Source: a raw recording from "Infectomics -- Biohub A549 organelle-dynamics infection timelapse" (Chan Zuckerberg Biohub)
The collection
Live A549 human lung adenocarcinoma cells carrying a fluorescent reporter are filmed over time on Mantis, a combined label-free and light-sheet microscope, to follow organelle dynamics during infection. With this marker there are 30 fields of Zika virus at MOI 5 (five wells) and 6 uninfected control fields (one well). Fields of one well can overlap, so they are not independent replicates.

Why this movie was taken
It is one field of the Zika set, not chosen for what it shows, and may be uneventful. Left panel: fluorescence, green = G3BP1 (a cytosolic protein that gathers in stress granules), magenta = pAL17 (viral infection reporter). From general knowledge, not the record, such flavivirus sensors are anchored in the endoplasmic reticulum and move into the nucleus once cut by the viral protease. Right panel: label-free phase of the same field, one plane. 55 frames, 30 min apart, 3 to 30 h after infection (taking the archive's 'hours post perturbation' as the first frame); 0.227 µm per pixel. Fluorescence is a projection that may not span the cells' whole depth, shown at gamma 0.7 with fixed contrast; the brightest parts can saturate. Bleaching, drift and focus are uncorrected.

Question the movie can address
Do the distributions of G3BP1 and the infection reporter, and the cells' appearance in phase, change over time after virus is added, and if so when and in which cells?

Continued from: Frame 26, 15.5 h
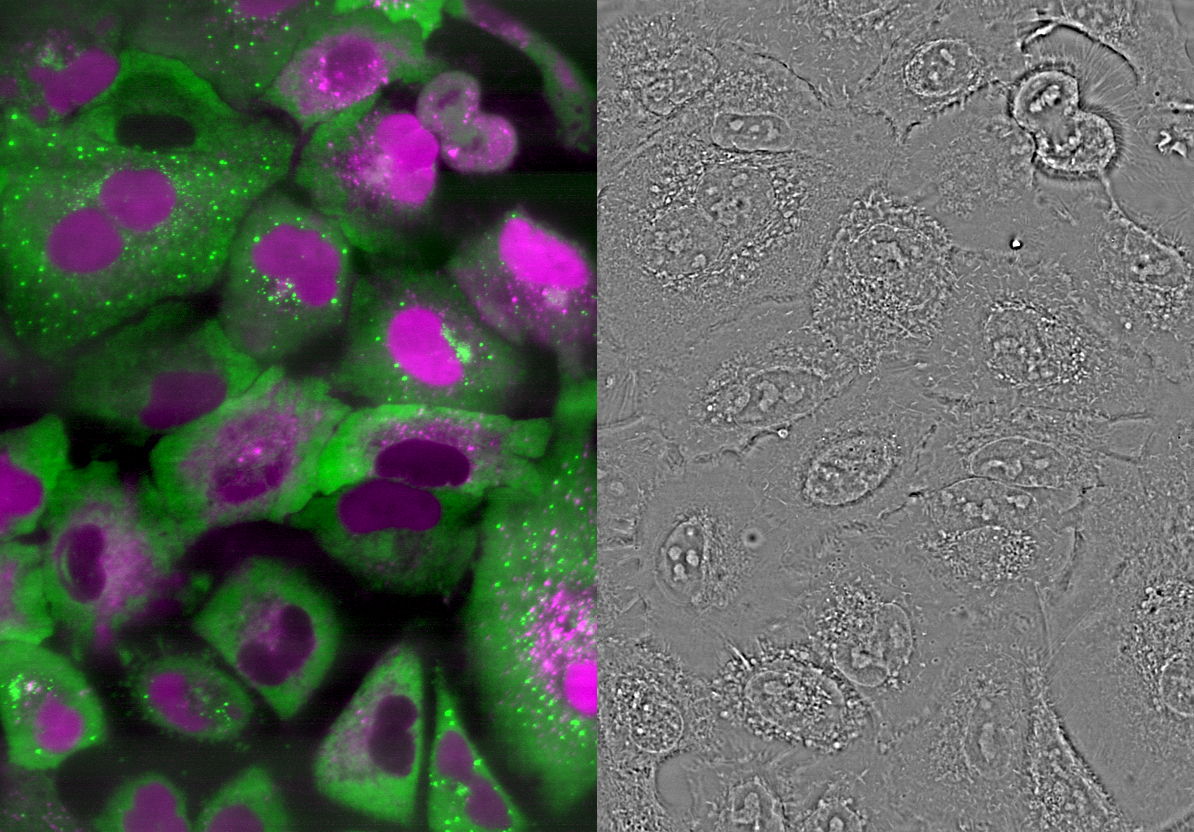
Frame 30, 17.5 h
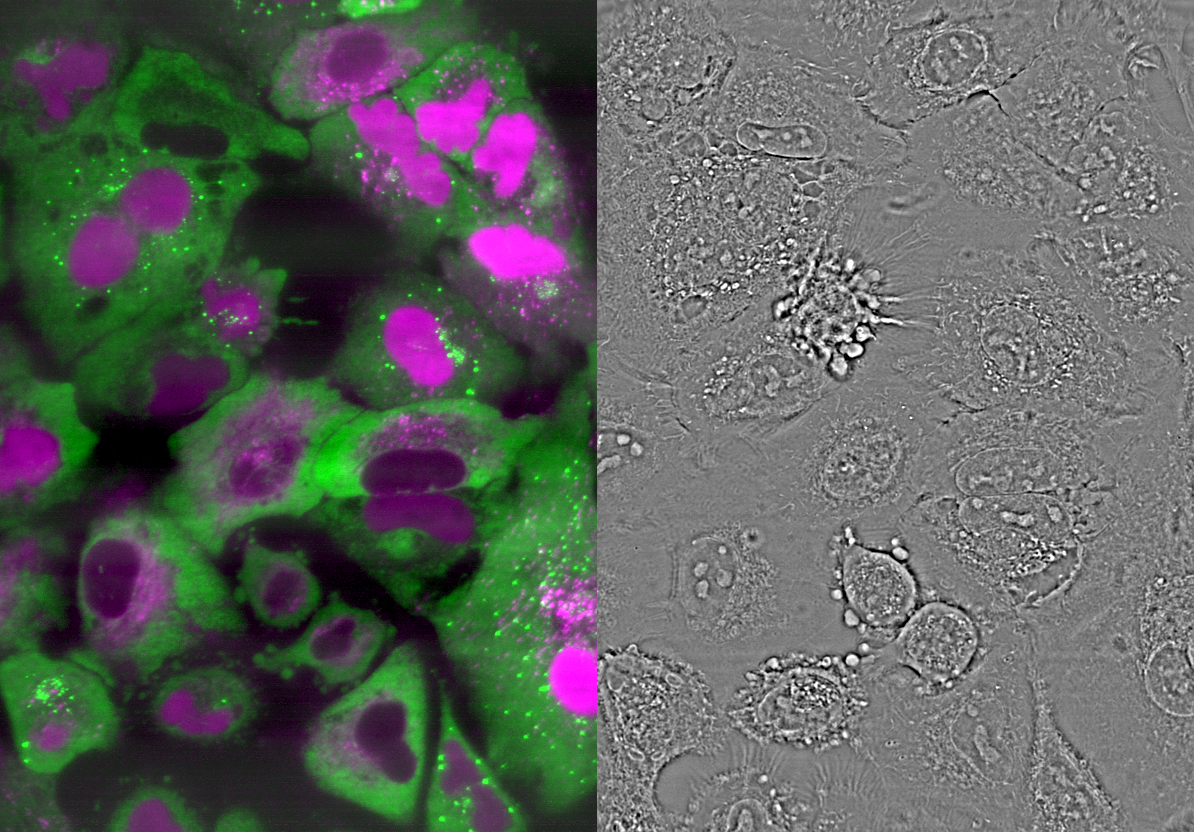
The first stress-granule responder is now probably starting to die. It stays spread, with granules around its nucleus, through 17.0 h, then within 30 min collapses into a knobbly, blebbing body with a shrunken nucleus, leaving retraction fibres behind. This resembles apoptosis after hours of stress. Dividing cells here also contract within 30 min, but they lose their distinct nucleus and soon appear as two; this cell keeps a single shrunken nucleus, so death fits better, and the outcome must be followed.

Meanwhile, a lower cell with a dim nucleus and diffuse G3BP1 divides. It is a sphere around a dark, plate-like chromosome mass at 17.0 h and two daughters at 17.5 h, their re-formed nuclei still fairly dim. The upper-right daughters instead respread by 16.0 h and their nuclei brighten strongly by 16.5 h, consistent with re-import of already cleaved reporter, perhaps plus continuing cleavage.

G3BP1-containing patches become clearer beside several bright nuclei, possibly at replication regions. The binucleate cell's granules thin while vacuoles appear at its edge, suggesting partial disassembly and membrane stress.

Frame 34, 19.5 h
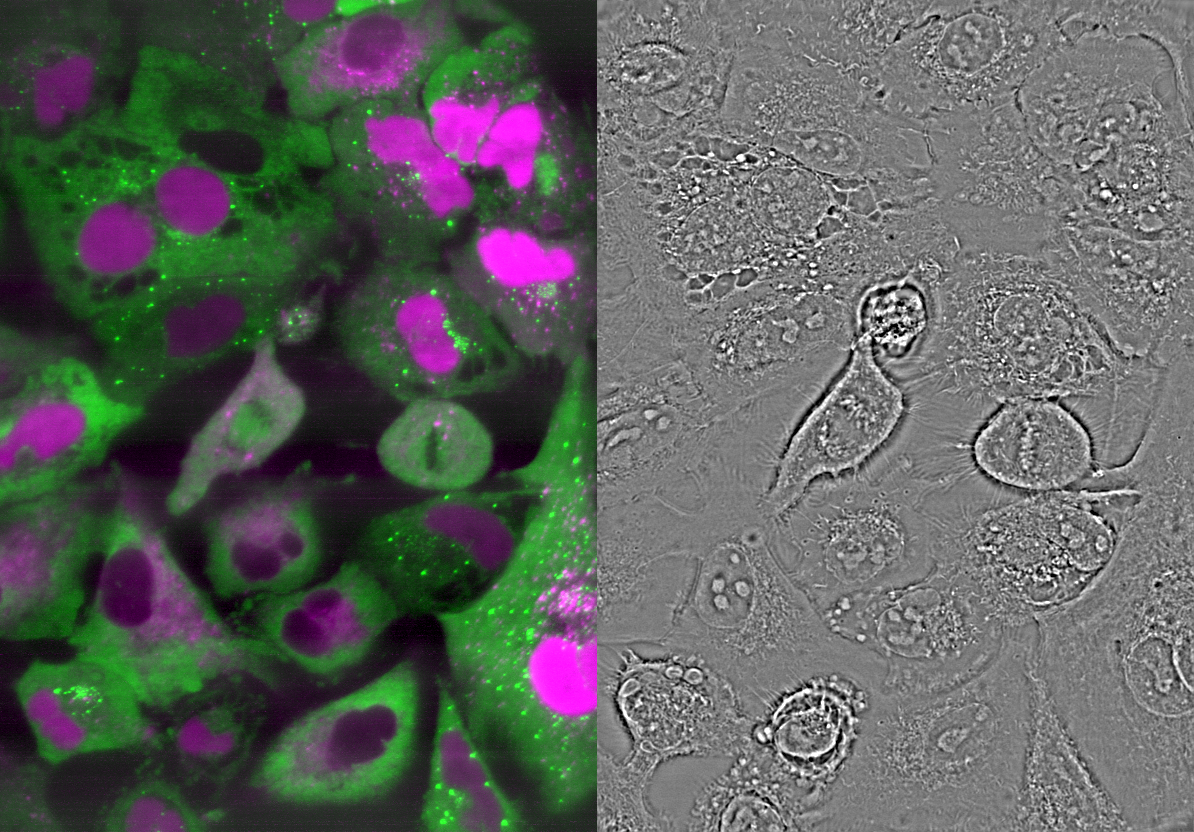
Stress responses spread while cells without visible granules keep dividing. The cell below the two adjoining dim-nucleus cells condenses G3BP1 into granules from 18.0 h, and its cytosol dims as they multiply by 18.5 h. The cell just below the binucleate one is still diffuse at 19.0 h but granular at 19.5 h. Its nucleus is only moderately bright, so a strong reporter rise need not come first.

The first responder's collapse proves lasting: its nuclear reporter fades from 18.0 h and it shrinks to a granule-bearing remnant without respreading, supporting death, probably with nuclear leakage.

Both adjoining cells change between 19.0 and 19.5 h. One rounds around a G3BP1-free metaphase plate; the other contracts as G3BP1 enters its former nuclear area, suggesting nuclear envelope breakdown in early mitosis. The 17.5 h daughters respread, with lobed nuclei.

The binucleate cell's vacuoles enlarge and exclude G3BP1. Zika causes ER-derived vacuolation in other cells, though endosomal swelling is possible. Its granules persist, so the disassembly I suggested was at most partial.

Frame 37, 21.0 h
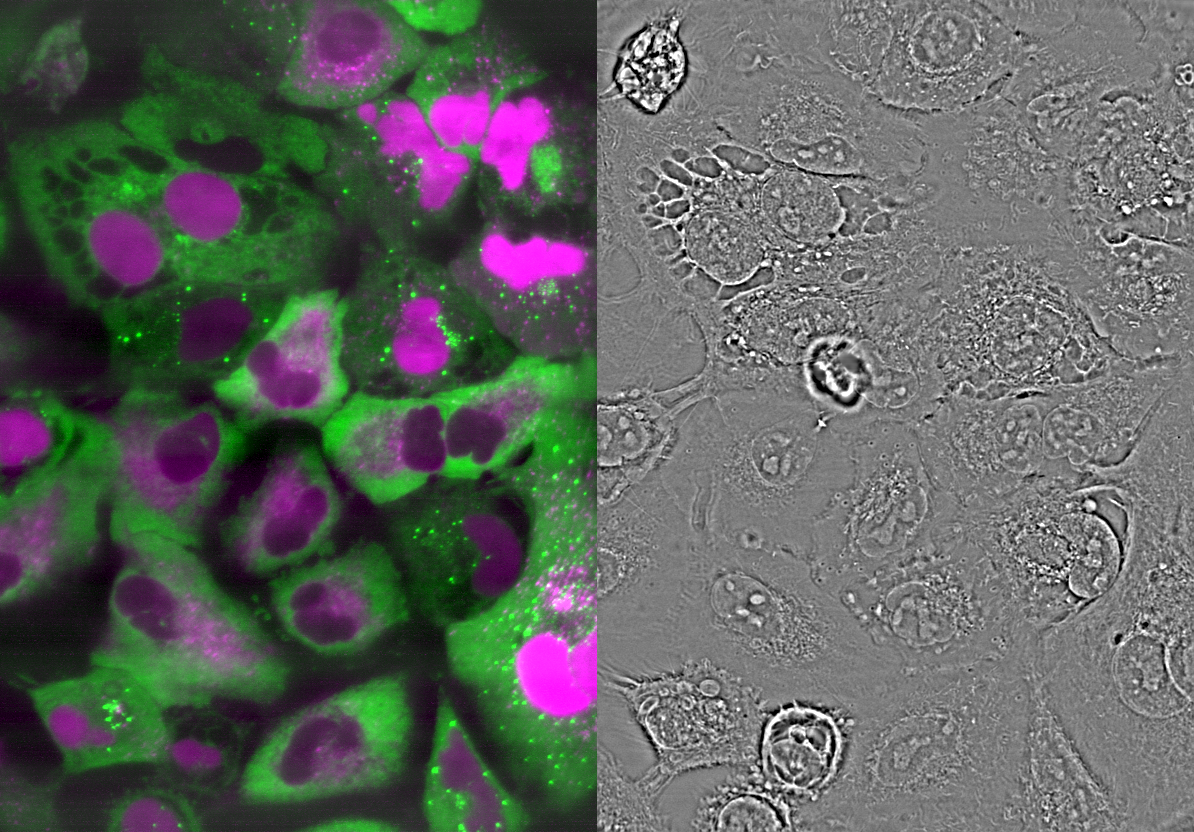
Both mitotic cells finish dividing by 20.0 h, each giving two daughters with re-formed nuclei. The contracted cell is confirmed as mitotic, though reaching daughters within 30 min suggests it was further along than the early stage I proposed. All four daughters spread by 21.0 h with dim nuclei and diffuse G3BP1, giving no sign that mitosis alone raises the nuclear reporter or triggers granules.

A second cell probably dies: the upper-left one, spread with a reporter-positive nucleus at 19.5 h, is a cluster of blebs by 20.0 h. Its nuclear signal is lost, and it remains compact through 21.0 h, resembling apoptosis.

The binucleate cell's vacuoles keep enlarging while its peripheral granules thin and G3BP1 gathers into a patch beside one nucleus, a shift seen in earlier responders. Partial disassembly is therefore again plausible. The granular cell below the new right-hand daughters develops a G3BP1-free crescent beside its nucleus, possibly another large vacuole.

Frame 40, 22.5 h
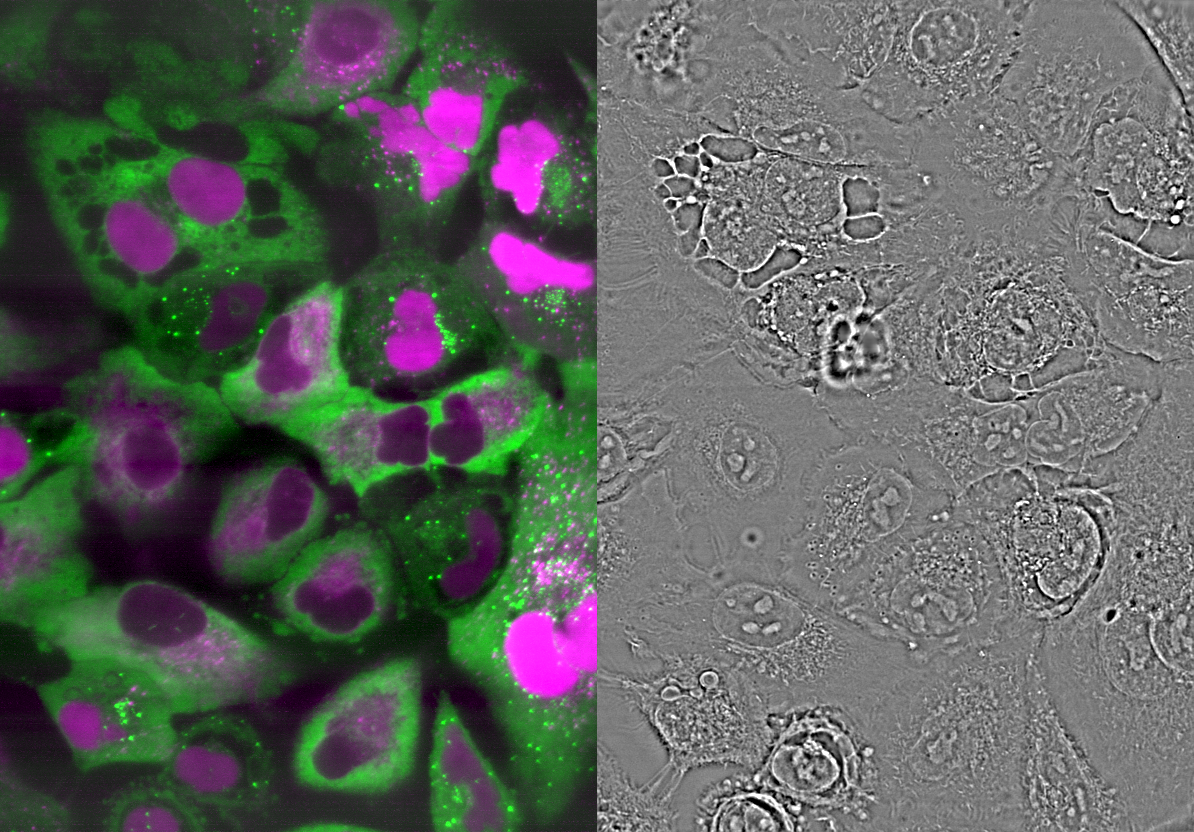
Vacuolation is spreading among the cells with bright nuclear reporter or granules. In the binucleate cell, the many small vacuoles opposite the earlier cluster give way to two large ones by 22.0 h, probably by fusion and swelling. The second candidate gains clear vacuoles along its lower edge, and its nucleus is pinched to a dumbbell by 21.5 h, with the G3BP1 patch in the waist, perhaps because the patch presses on it. These compartments exclude G3BP1, but whether they derive from ER or endosomes remains open.

In the granular cell with the G3BP1-free crescent, the nucleus bends into a crescent around granule-rich cytoplasm, perhaps pushed by an expanding replication region or a vacuole. A rounded lower cell holds large vacuoles around a reporter-positive nucleus. Its surface was knobbly from about 16.5 to 19.5 h, is smooth at 21.5 to 22.0 h and blebs again at 22.5 h, when its G3BP1 becomes punctate. Blebbing has therefore come and gone for hours without killing it, and its nuclear reporter persists.

The neighbour above the binucleate cell, which has almost no reporter, has a round G3BP1 patch beside its nucleus, present since 20.5 h, so such patches are not confined to bright nuclei.

Cells with dim nuclei and diffuse G3BP1, including the recent daughters, remain intact and motile. Short G3BP1-positive rods sharpen over one dim nucleus, possibly envelope folds containing cytosol.

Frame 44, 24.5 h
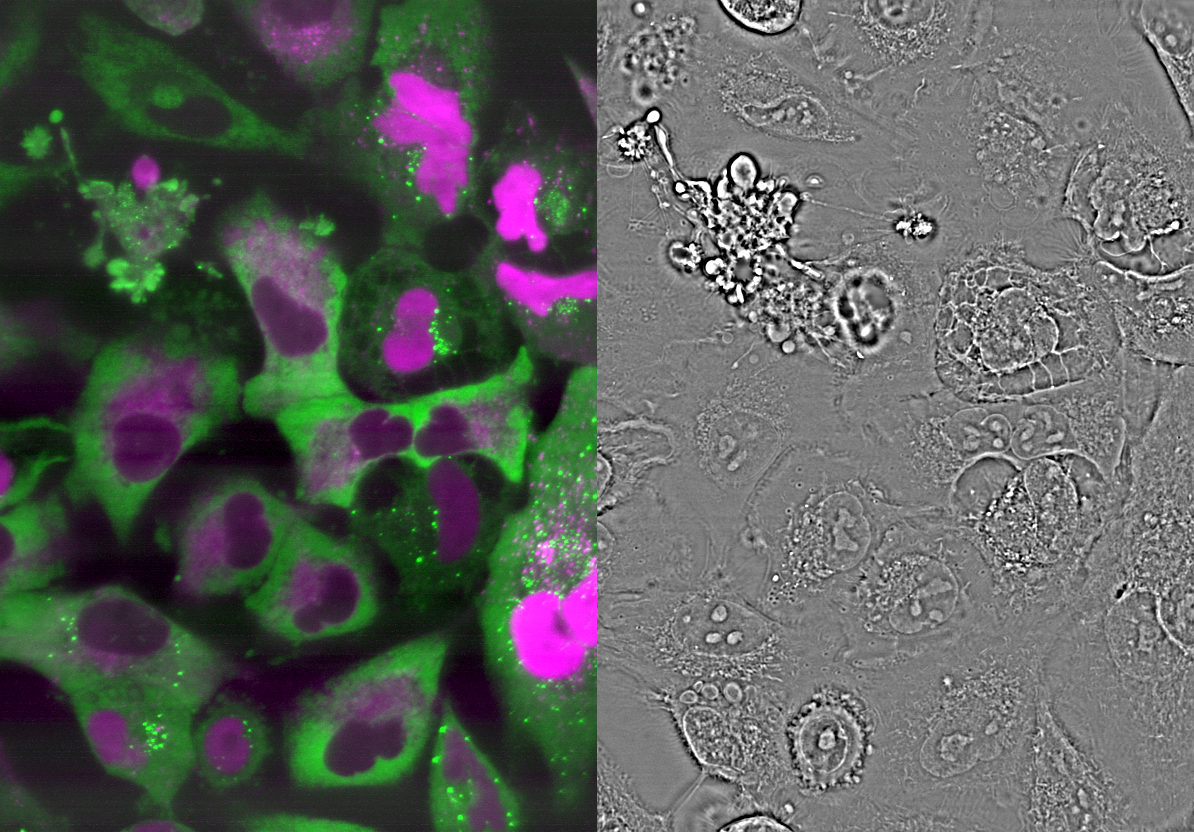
Infection-associated stress now ends in sudden death for two touching cells. The vacuolated binucleate cell and the granular cell just below it are still spread at 23.0 h, but by 23.5 h both have collapsed into blebbing, fragmenting remnants that do not recover. Most nuclear reporter is lost, apart from one small reporter-filled sphere clinging to the remnant, probably a nuclear fragment, while G3BP1 persists in many blebs. This fits apoptosis; vacuole-associated death remains possible, though the lower cell lacked such large vacuoles. Whether one death triggered the other is unknown. A dim-nucleus neighbour spreads into the vacated space.

The second candidate's vacuoles now surround its nucleus, leaving G3BP1 only in thin strands of cytosol and a persistent perinuclear patch. It may be following the binucleate cell's course.

The crescent nucleus has relaxed to a bean shape since 23.0 h while vacuoles enlarge alongside, so that deformation was reversible. The cell with nuclear rods forms G3BP1 granules by 23.5 h and has more at 24.0 h with its nucleus still dim, again showing that a strong reporter rise need not come first. The blebbing lower cell stays intact, and its large vacuoles are no longer distinct from 23.5 h, so its death is unconfirmed.

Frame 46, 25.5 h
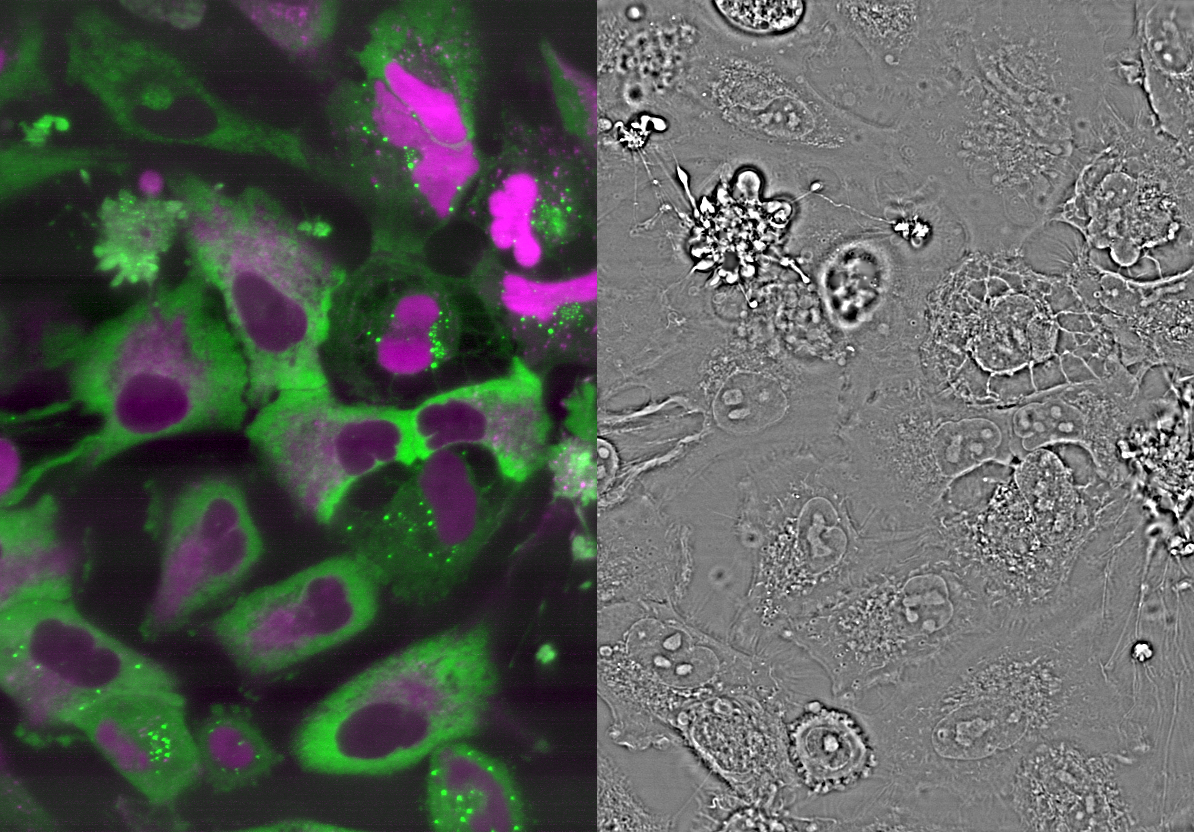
A third kind of cell history now ends in abrupt collapse: the very large flat cell, which cleared and then rebuilt its stress granules, probably dies. It is still broadly spread at 24.5 h with granules and an intensely reporter-positive nucleus, but by 25.0 h it has become a mass of blebs, with long retraction fibres marking its former territory. The bright nuclear reporter is gone while G3BP1 remains in the blebs, as in the earlier deaths, consistent with apoptotic contraction and nuclear breakdown. It showed no large vacuoles beforehand, so extensive vacuolation is not needed for this collapse.

The heavily vacuolated second candidate, by contrast, stays spread with its perinuclear G3BP1 patch, so vacuolation does not mean immediate death either.

The granular cell near the lower right edge shortens from a spindle to a compact oval by 25.0 h and keeps its granules, which look larger, perhaps through fusion. The two dim-nucleus neighbours separate and remain granule-free. The blebbing lower cell stays intact, with its nuclear reporter retained.

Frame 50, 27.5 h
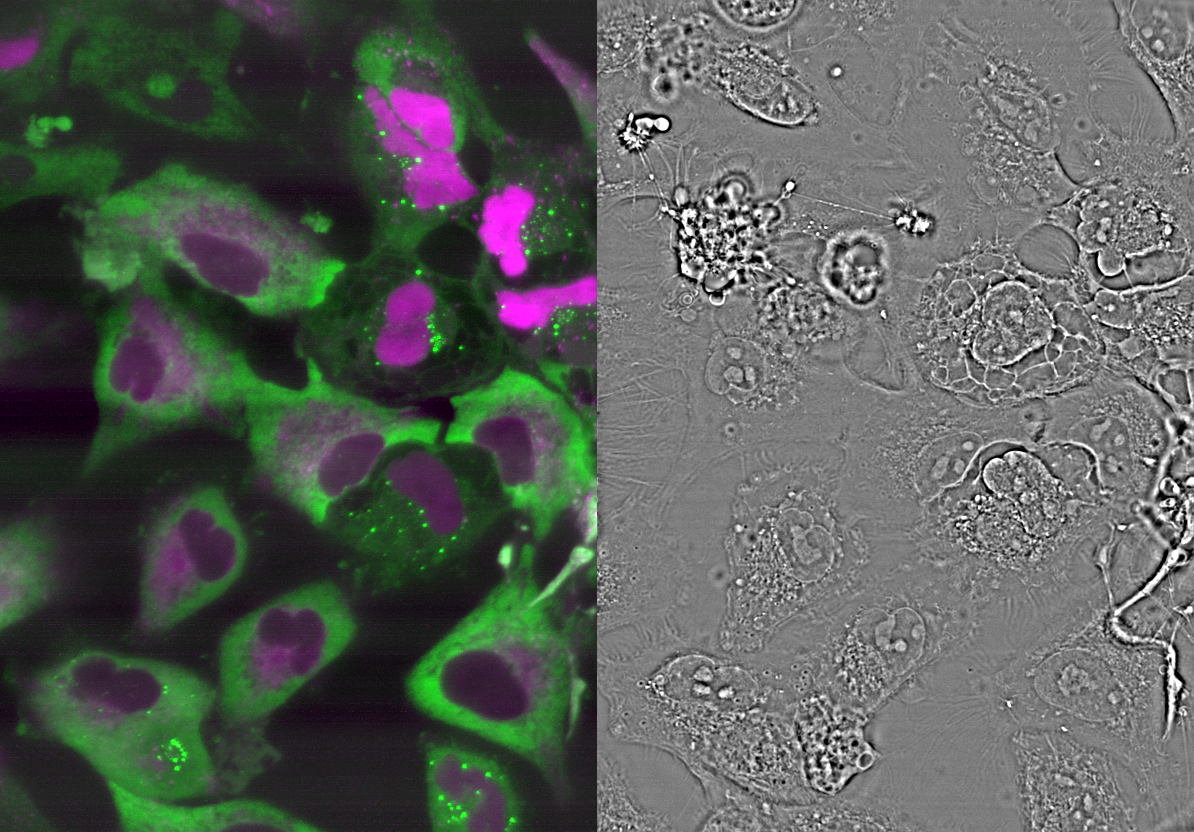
The blebbing lower cell now almost certainly dies, but differently from the earlier collapses. By 26.0 h it is a smooth sphere with a fading nuclear reporter; by 26.5 h it is a vesiculated, irregular body that has lost most of both G3BP1 and reporter, and it does not recover. Losing cytosolic protein, rather than packing it into blebs, suggests that its plasma membrane ruptured. The binucleate cell's remnant loses its last reporter-filled sphere by 26.5 h and then dims in G3BP1 as a living neighbour spreads over it, as expected if apoptotic bodies later become leaky.

The lower-left granular cell beside that dying cell follows yet another course. Its reporter-positive nucleus shrinks and fades from about 25.0 h and is barely detectable by 27.5 h, yet the cell keeps its granule cluster and cytosolic G3BP1 and does not bleb. Nuclear leakage or loss without collapse is possible, as is the overlap of the neighbour spreading across it.

The collapsed large flat cell is still reorganising: from 26.0 h G3BP1-containing cytoplasm fills long, beaded processes along its former territory, perhaps apoptotic protrusions or swollen retraction fibres.

The vacuolated second candidate stays attached with its bright nucleus and perinuclear G3BP1 patch. The granular cell below the paired daughters also stays attached. Those daughters draw apart until a gap opens between them at 27.5 h, their nuclei still dim and G3BP1 diffuse.

